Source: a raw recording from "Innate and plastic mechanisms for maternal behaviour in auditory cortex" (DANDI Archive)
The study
The authors image calcium in excitatory or inhibitory neurons of the auditory cortex of female mice while playing pure tones, recorded pup distress calls, or calls morphed to be faster or slower. They ask how much of the cortex's sensitivity to pup calls is innate, and how experience with pups and oxytocin shape it.

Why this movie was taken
It is one of many recordings collected to compare sound responses across mice, sounds and stages of experience; nobody chose it for what it shows, and it may be uneventful. Mouse NV58 (C57BL/6) was a virgin female co-housed with a mother and litter while slowed pup calls were played; she was imaged 24 h after first retrieving pups. In vivo two-photon imaging of a calcium indicator (type not recorded) in excitatory neurons; a cell brightens as calcium rises with firing. During imaging, pup calls with changed intervals between syllables were played; sound times are not stored. One grey panel, 58.62 s (raw frames 580-813 of 2020, about 3.9 per s). Running mean of 5 frames (1.3 s), so brief changes are blurred; lightly smoothed, fixed contrast; remaining flicker is photon noise. No motion or bleaching correction. Scale not recorded; the view may be rotated or mirrored.

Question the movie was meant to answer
Do excitatory neurons change brightness while morphed pup calls are played, and if so which cells and when?

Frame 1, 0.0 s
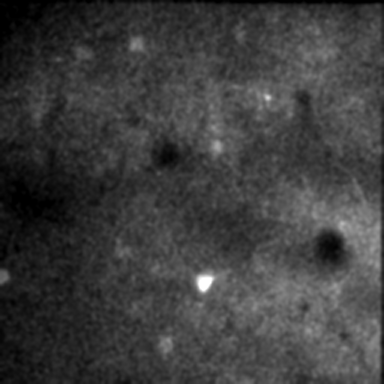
Excitatory neurons of the auditory cortex sit here in a felt of their own and their neighbours' dendrites and axons, and the calcium indicator reports their firing: each spike opens voltage-gated calcium channels, and cytosolic calcium rises quickly, then falls over roughly a second or less to a few seconds as pumps and exchangers clear it. In auditory cortex generally, tone-driven input reaches these cells through thalamus and local circuits, while inhibitory neurons keep responses brief and sparse. The experiment probes whether cells in a virgin who has just begun retrieving pups respond to calls with altered syllable timing, since co-housing and oxytocin are thought to reshape that tuning.

At this moment most of the population looks quiet. The neuropil gives a diffuse, uneven glow, and only a handful of cell bodies stand out faintly above it. One compact soma is far brighter than the rest; a single frame cannot tell sustained firing from heavy indicator expression or an unhealthy, calcium-loaded cell. The small bright spot elsewhere may be a process or bouton. The round dark gaps are probably blood vessels crossing the plane, which lack indicator, and the broader dim areas may lie beneath surface vessels. Resting brightness alone says little about sound responses; changes from this baseline will.

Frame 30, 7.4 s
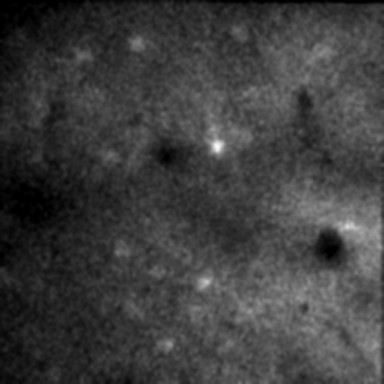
The brightest neuron was coming down from a burst of firing: its soma sits at the display ceiling for about 2 s, which hides the early decay, then falls to roughly half by 3.8 s and to a faint level by about 5 s, as pumps and exchangers clear calcium and the indicator releases it. This reversal argues against the earlier idea that heavy expression or chronic calcium loading explained its brightness. A cell at the field's edge also fades, over about 4 s, so it too was probably clearing an earlier load.

A different neuron, near the smaller round vessel, then takes its turn. It sinks almost into the neuropil by about 4 s, then brightens by 6.1 s and is brighter still at 7.4 s, so it has probably begun a new bout of spiking. Beside the larger vessel, a thin process lights up near 1.3 s and is gone by 2.6 s, probably a brief dendritic or axonal calcium event; another short segment there is bright at 7.4 s.

The vessels and fainter somata stay put, making a focus shift unlikely for these changes. Activity is sparse and staggered; without sound times, evoked and spontaneous firing cannot be separated.

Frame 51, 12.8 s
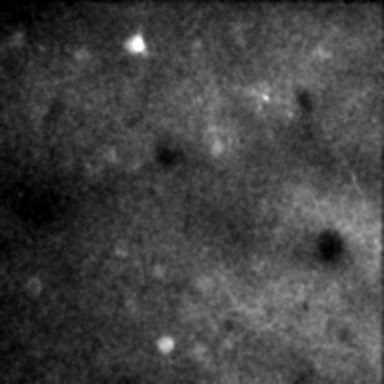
A small group fires close together near 9 s and another neuron follows later, while the bout near the smaller round vessel winds down. That soma dims steadily from 7.4 to about 11 s and then stays faint, as expected when spiking stops and calcium is cleared. A soma at the far lower edge jumps from faint to very bright between 8.2 and 9.2 s, then declines slowly and is still bright at 12.8 s. That asymmetry fits a burst with slow clearance, perhaps with a few later spikes. Over the same second, a soma on the opposite side of the smaller vessel gives a weaker transient, highest near 9.5 to 10 s, and a small spot near the elongated dark vessel flares and is nearly gone by 11 s.

An upper soma begins brightening by 11.8 s and is much brighter at 12.8 s; averaging could stretch an abrupt onset into this ramp. A second spot by the elongated vessel appears slightly offset at 12.8 s, so probably two sites on dendrites or axons were active separately. The segment beside the larger vessel has faded.

The cluster near 9 s could reflect shared input, a call or chance. Most cells stay near baseline, so no population-wide response is visible, though sparse call responses remain possible.

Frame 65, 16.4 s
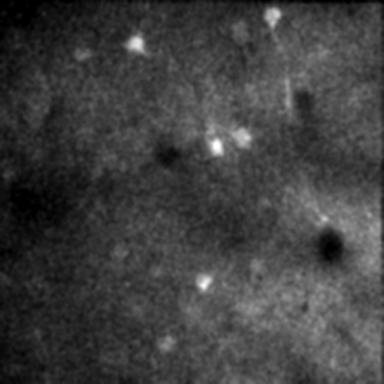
Several neurons now fire close together, after a stretch of sparser onsets. A ring-shaped soma at the far lower left, dark at its nucleus, brightens to a peak near 13.8 s and fades by about 15.5 s, a modest bout of firing. Overlapping with it, a long, branched, dendrite-like process flares at 13.3 s and fades by about 15 s; no adjoining soma is evident, so its parent may lie outside the plane.

A soma in the lower middle begins brightening by 14.1 s, peaks near 15.1 s and is already dimming at 16.4 s. Between 15.1 and 16.1 s, the soma near the smaller round vessel brightens sharply again, its immediate neighbour appears, and a soma at the upper edge lights up. These three nearly coincident onsets could reflect shared input, perhaps a call, or a spontaneous volley; the 1.3 s averaging hides their exact order.

The upper-edge neuron brightens with a thin process and an aligned segment beside the elongated vessel. These probably belong to one neurite, with spikes carrying calcium entry along it.

The two earlier active somata dim gradually, consistent with calcium clearance. Most cells remain quiet, so even this cluster is sparse.

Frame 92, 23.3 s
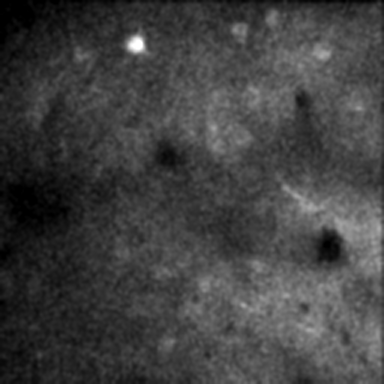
The clustered volley dies away without recruiting the wider population, and one neuron then fires again. The soma near the smaller round vessel dims from 16.4 s; its neighbour holds until about 17.4 s, then follows, and both are close to neuropil level by 22 to 23.3 s. The lower-middle soma also fades, as does the upper-edge neuron, whose neurite goes dark before its soma, probably because thin processes clear calcium faster.

The bright upper soma had been dimming until 18.7 s, but reverses by 20.0 s and stays very bright from 21.0 to 23.3 s. New spikes probably added calcium before the earlier load had cleared, with firing perhaps continuing.

Two short neurites in the lower right light up at 22.0 s and fade by 23.3 s, when a longer one brightens beside the larger vessel. No parent soma is evident. Small dark gaps sharpen there, so a slight focus shift could contribute to these and other faint changes, but hardly to the large somatic rebound.

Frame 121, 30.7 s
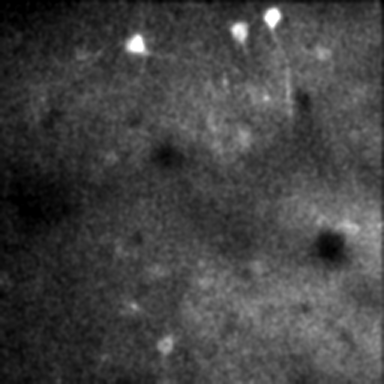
Firing passes through small groups of neurons in turn, ending in a strong, nearly paired activation. Near the smaller round vessel, the roles are reversed: the neighbour, which merely accompanied the earlier volley, now brightens from 25.9 s, peaks near 27 s and then fades, while the soma that had led before rises only weakly. Two short neurites flare near that vessel at 27.1 s, and the soma across it gives a modest transient around 28 s.

Between 28.2 and 29.4 s, two adjacent upper-edge neurons become very bright, the one nearer the field's centre about half a second ahead, along with thin, roughly parallel processes tapering from their somata. These are probably pyramidal dendrites carrying spike-driven calcium entry. One process now runs continuously beside the elongated vessel, strengthening the earlier single-neurite reading. By 30.7 s both processes are dimmer, and the leading soma has begun to decline.

The upper soma clears its calcium until about 29 s, then fires again and is saturated by about 30.2 s, showing its own fine processes. A lower soma brightens in a ring by 30.7 s, consistent with indicator excluded from its nucleus. Shared local or call-driven input could explain these closely spaced onsets, but so could chance. Most cells remain quiet.

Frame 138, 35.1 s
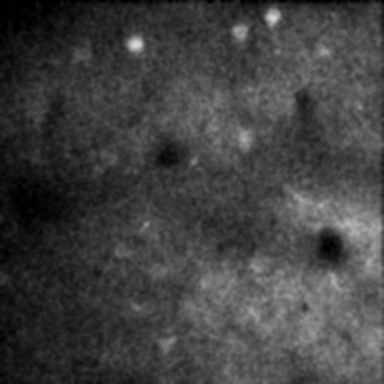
The network settles after the paired activation, with one more brief burst near the smaller round vessel. The upper-edge neuron that fired first clears calcium steadily, while its partner stays at the display ceiling until about 32.5 to 33 s and only then dims, so its spiking probably lasted longer. Their dendrites have faded by about 31.5 to 32.3 s, before the somata, which remain visible at 35.1 s; a high surface-to-volume ratio probably speeds extrusion from thin processes. The upper soma stays near the ceiling until about 33.5 s, hiding its early decay, then dims.

Near the smaller round vessel, the same neighbour that led the last bout brightens again by 31.5 s, peaks around 32.3 s and falls almost to its starting level by 35.1 s. The cell beside it rises only weakly at 31.5 s, so any shared input drove the two unequally. The lower ring-shaped soma is fading by about 32.8 s.

A process beside the larger vessel dims after 31.5 s, and another appears at 35.1 s where one was lit near 23 s, so the same fibre is probably active again. The lower soma's outline also changes from ring to triangle, so a slight focus shift may contribute. Most neurons remain quiet.

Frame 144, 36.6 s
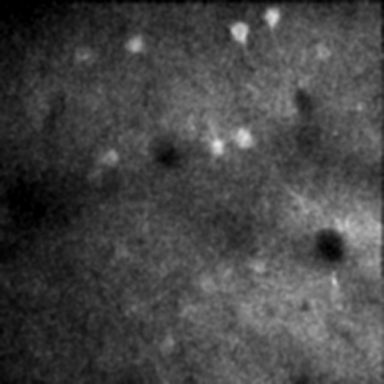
Several neurons fire again almost together, in the most widely shared activation so far. Near the smaller round vessel, one soma emerges from the neuropil by about 35.8 to 36.1 s and its already visible neighbour brightens alongside it; both are bright at 36.6 s. The first shows a short process, probably a dendrite sharing its calcium rise. The soma across that vessel also begins to brighten, as it has before in weaker bouts. The paired upper-edge neurons stop dimming and brighten again by 36.3 to 36.6 s, their fine dendrites reappearing, so new spikes probably added to uncleared calcium. The other upper soma keeps dimming, so the drive is selective.

Shared input, perhaps a call, or a spontaneous volley could explain the clustering, and averaging hides the exact order. The process beside the larger vessel is already fading, probably as its own brief calcium event ends. The triangular soma softens and some small spots vanish, so a slight depth shift may accompany these changes, but the landmarks hardly move and it would not explain strong, selective rises in five separated somata.

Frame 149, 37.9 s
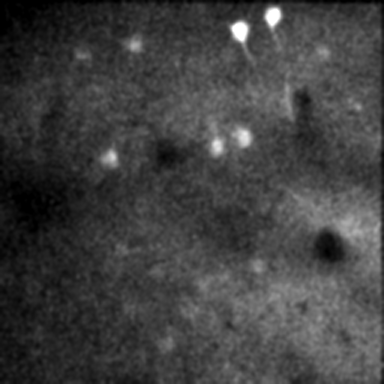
The shared activation now builds unequally. The paired upper-edge neurons keep accumulating calcium, reaching the display ceiling by about 37.4 s, so spiking probably continued and their true peak is hidden. Their dendrites brighten too. The right-hand cell's process links up with the segment beside the elongated vessel by 36.9 to 37.4 s, again supporting a single neurite, and the link is already fading at 37.9 s while the soma stays saturated.

Near the smaller round vessel, the first soma and its short process peak around 37.1 s and then dim slightly, while its neighbour holds, so their bouts differ in length. The soma across that vessel brightens steadily through 37.9 s, a later and slower build-up that probably reflects continuing spikes.

The neurite beside the larger vessel has almost faded by 37.6 s, as its calcium clears. The other upper soma continues dimming, and most neurons stay quiet.

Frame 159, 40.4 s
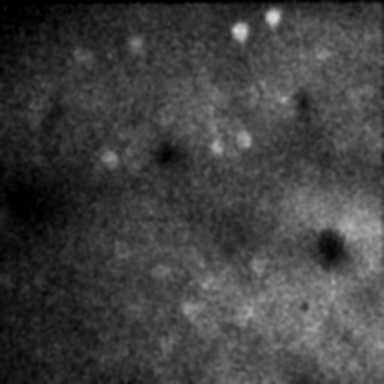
The shared activation ends and calcium clears from all its members, with no new large burst replacing it. The paired upper-edge neurons still look saturated until about 39.2 s, then drop below the display ceiling by 40.4 s. Their dendrites thin out from 38.4 s and are almost lost by the end, so the processes again empty before the somata. The neurite beside the elongated vessel is largely gone by 38.7 s; a small spot left near it from 39.7 s could be a separate site.

Near the smaller round vessel, the first soma dims early, while its neighbour stays bright longer and falls mainly after 39.2 s. The soma across that vessel also declines, so its rise and fall fit a transient.

Faint somata emerge in the lower middle from 39.7 s. They may be starting weak bouts of firing, or a small depth shift may be revealing them, since some vessel outlines and small dark gaps change slightly too; the rest of the tissue pattern stays much the same.

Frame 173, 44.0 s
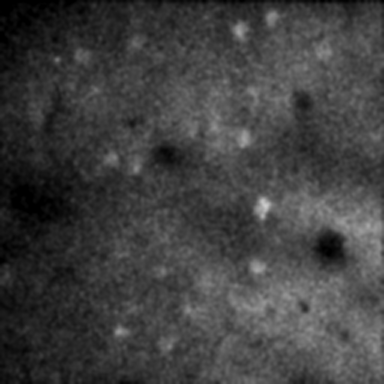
Activity moves to a different set of cells and processes while the earlier group keeps clearing calcium. The paired upper-edge neurons dim steadily, and of the two somata near the smaller round vessel, the first sinks into the neuropil while its neighbour stays faint.

Two short neurites below the larger vessel light up together by 41.0 s, peak near 41.7 s and are nearly gone by 42.7 s. They lie where the short pair flared near 22 s, so the same fibres are probably active again. Two longer, roughly parallel processes then flare at 42.2 to 42.7 s and vanish by 43.5 s; these lie elsewhere from the long process that followed the pair near 23 s, so the sequence itself does not repeat. No parent soma is evident.

A soma between these fibres and the smaller vessel emerges at 42.2 s, is very bright by 43.5 s and holds near that level, probably a new burst. One below it brightens more modestly from 41.7 s, and a soma toward the lower edge rises from about 42.5 s to a peak near 43.8 s, so several cells may share this activation. Small dark gaps sharpen from 43.5 s, so a slight depth shift could add to the fainter rises, but hardly the strong one.

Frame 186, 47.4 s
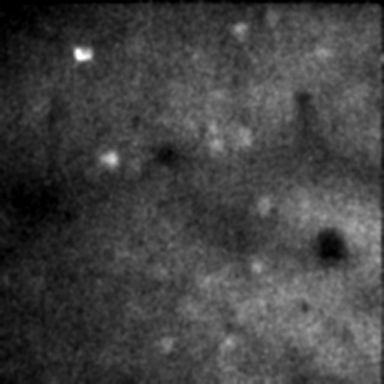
Two separated neurons fire almost together while the previous group winds down. A faint upper soma, lying beside the upper cell that fired repeatedly earlier but distinct from it, brightens slightly at 45.1 s and reaches the display ceiling by about 46 s; by 47.4 s its outer parts are dimming although its core is still saturated. So large a jump despite the averaging fits a strong burst. The earlier upper cell stays near its faintest level. The soma across the smaller round vessel starts up by 45.1 s, is bright by 45.6 s and holds to 47.4 s, so spiking probably continued. Shared input, perhaps a call, could time both cells, but so could chance.

The neuron that fired near 43.5 s has cleared about half its calcium signal by 46.3 s and more by 47.4 s. The upper-edge pair dims unequally, one of them pausing briefly near 45 s. From 46.8 s, a soma on the near side of the smaller vessel re-emerges modestly, perhaps the start of a weaker bout.

The soma toward the lower edge fades by about 45 s while the small dark gaps are still sharp, so its brief rise was probably a calcium transient. Most neurons stay quiet.

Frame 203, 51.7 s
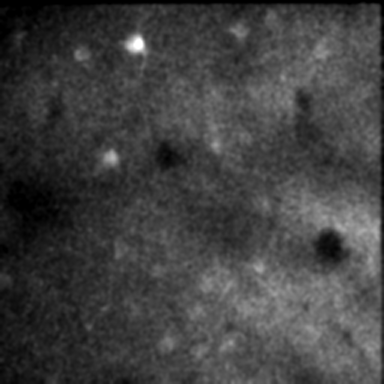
Calcium clears from one upper neuron just before a strong burst begins in another a short distance away. The first leaves the display ceiling and drops steeply between 47.6 and 48.9 s, rises slightly again near 50 s, probably with a few more spikes, and then fades to a dim ring with its nucleus dark. That nuclear exclusion suggests a cell recovering normally from a burst rather than one loaded with calcium.

The soma across the smaller round vessel stays bright until about 50.2 s, wavering as if fed by repeated spikes, before declining; its spiking probably outlasted the upper cell's main burst despite their shared onset. On the near side, two neurons make a weaker bout, strongest around 48.1 to 48.9 s and nearly over by 51.7 s. Over the same time, the cell at the field's edge that was bright at the very start fires again, peaking near 48.9 s and fading by about 51 s.

The new upper burst belongs to the cell that fired repeatedly earlier: it is near its faintest at 50.2 s, visible at 50.9 s and saturated by 51.7 s, with a thin process, probably a dendrite, lit beneath it. Its solitary onset gives no sign of a population-wide call response.

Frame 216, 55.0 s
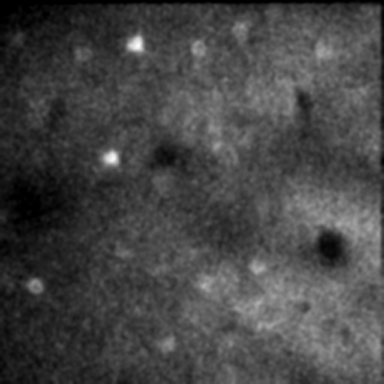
The neuron across the smaller round vessel fires again before clearing its earlier calcium load, while the upper neuron's burst runs down. The first brightens from 52.2 s, peaks around 53.2 to 53.8 s and has dimmed only slightly by 55.0 s. Its rise starts roughly a second after the upper neuron's. Near 45 s it had risen with the other upper cell instead, so its partners vary, and shared input remains possible but unproven.

The upper soma stays saturated until about 53.2 s, then slowly dims. Its downward process fades by 52.7 s, while a sideways one stays visible until about 53.2 s. Branches may clear calcium at different rates, or a small depth shift may have changed which one lies in the plane.

Two ring-shaped somata, one near the top and one at the far lower left, emerge at 54.5 s and strengthen by 55.0 s, with nuclear exclusion clear in both. The lower-left cell is not new: it brightened the same way at 13 to 14 s and more weakly near 21 s. These look like bouts of firing, though a slight shift could add to them, as with the faint soma beneath the smaller vessel.

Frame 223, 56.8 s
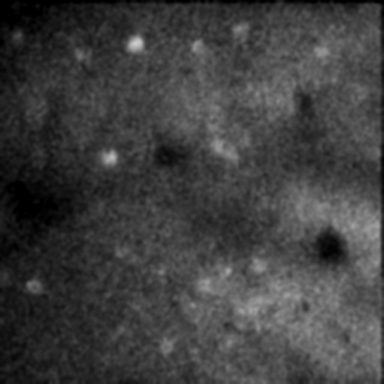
Calcium clears from the two strongly active neurons while several weaker bouts peak elsewhere. The upper soma and the one across the smaller round vessel dim throughout, the latter faster, with no sign of new spikes. On the near side of that vessel, the soma that fired earlier rises faintly from about 55.3 s, and a ring-shaped soma just beneath it, not seen before, is clearest around 56 s and already fading at 56.8 s. The usual neighbour stays near its baseline, so the local partners have changed.

The two ring-shaped somata at the top and the far lower left peak around 55.3 to 55.8 s and then fade more slowly than they rose, the shape expected of calcium transients. A soma toward the lower edge, last bright near 44 s, flares weakly near 56 s.

Below the larger vessel, a branched fibre brightens to a maximum near 55.5 to 55.8 s and is mostly gone by 56.8 s, in the same place as the long process at 13.3 s, when the lower-left cell was also active. A small spot nearby appears at 55.8 s and outlasts it, suggesting a separate site. No parent soma is evident.

So many faint, near-simultaneous rises fit a weak shared activation; a small depth shift could exaggerate some, but the background pattern does not change with them.

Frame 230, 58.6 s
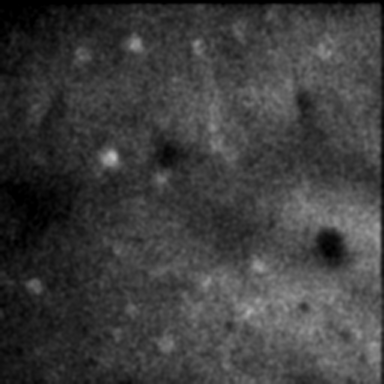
Calcium keeps clearing from the upper neuron, and the weak bout on the near side of the smaller round vessel ends, with both the earlier soma and the ring-shaped one beneath it sinking almost into the neuropil by 58.6 s. The neuron across that vessel breaks the trend: it stops dimming around 57 s and then holds a steady level well above the neuropil, so a few new spikes may be offsetting extrusion. A small spot below the larger vessel is strongest around 57.9 to 58.4 s, then weakens, probably another brief neurite event.

The two ring-shaped somata at the top and the far lower left also level off rather than returning to baseline, perhaps with slow clearance or occasional spikes. The faint soma beneath the smaller vessel re-emerges at 58.4 s; whether it is firing or a slight depth shift has revealed it cannot be settled here.

Over the movie, some excitatory neurons clearly change brightness in sparse, repeated bouts; without sound times, none can be assigned to the calls.

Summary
Excitatory neurons here convert spiking into calcium entry through voltage-gated channels. Pumps and exchangers then clear it, so each burst appears as a fast rise and slower fall. Activity stayed sparse and passed between small groups. A lower-middle neuron was clearing a large calcium load at 0 to 5 s. A few cells fired near 9 s, and several became active close together at 13 to 16 s. One upper neuron fired at 12 to 13 s, again at 20 to 23 s, near 30 s and at 51 to 52 s. The upper-edge pair lit up with their dendrites at 28 to 29 s, then joined the broadest activation at 36 to 38 s, with three neurons around the smaller round vessel. Clearance followed by about 44 s, as other cells brightened near 43 s. A second upper neuron fired at 45 to 46 s. A weaker group, including two ring-shaped somata, rose together near 55 s. Most cells stayed near baseline, and small depth shifts leave the faintest changes uncertain.

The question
The movie answers this partly. Some excitatory neurons clearly change brightness: the lower-middle cell (bright at 0.0 s, faint at 23.3 s), the first upper cell (23.3 and 51.7 s), the upper-edge pair and the three cells around the smaller vessel (37.9 s), and the second upper cell (47.4 s). Tissue around them stays in place, so movement hardly explains these changes. The movie cannot show whether calls caused them, because sound times are missing. The clustered onsets near 9, 16, 29, 36 and 55 s could be evoked or spontaneous. Averaging over 1.3 s also hides latencies and may bury brief responses, so quiet cells are not proven unresponsive. In another study of co-housed virgins, auditory cortical responses to pup calls grew up to the onset of retrieval and were lower 24 h later (PMC8387235), so strong population responses need not be expected at this stage.

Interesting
1. The neighbouring upper-edge neurons became active together at 28 to 29 s and again at 36 to 38 s, the second time with both cells on the near side of the smaller vessel. In another recording of the same field, these four cells again brightened together, shortly after a lateral tissue shift. They may share input, be connected, or follow the animal's movement or arousal. The co-activation is fairly secure, its cause is not. Movement tracking, shuffled-time correlations and paired recordings would test this.

2. Calcium signal left an upper-edge dendrite before its soma. The clearest case, free of display saturation, is at 16 to 18 s: the dendrite was near background while the soma still held about 85% of its peak. Slower decay in the soma than in dendrites is also reported for cortical layer 5 pyramidal cells (PMC6974354). A high surface-to-volume ratio probably speeds extrusion. I am moderately sure, since the dendritic signal is dim. Faster imaging plus a calcium-insensitive reference dye would test it.

3. Neurites flared repeatedly in the same places without an evident soma: a short pair at 22 and 41 to 42 s, a branched fibre at 13 and 55 s, and a process beside the larger vessel at 1, 23 and 35 s. The fibres are probably the same each time; that they belong to cells outside the plane is a guess. The lower-left ring-shaped soma was also active at 13 and 55 s, which may be chance. Volumetric imaging or sparse labelling to trace the parents would test it.

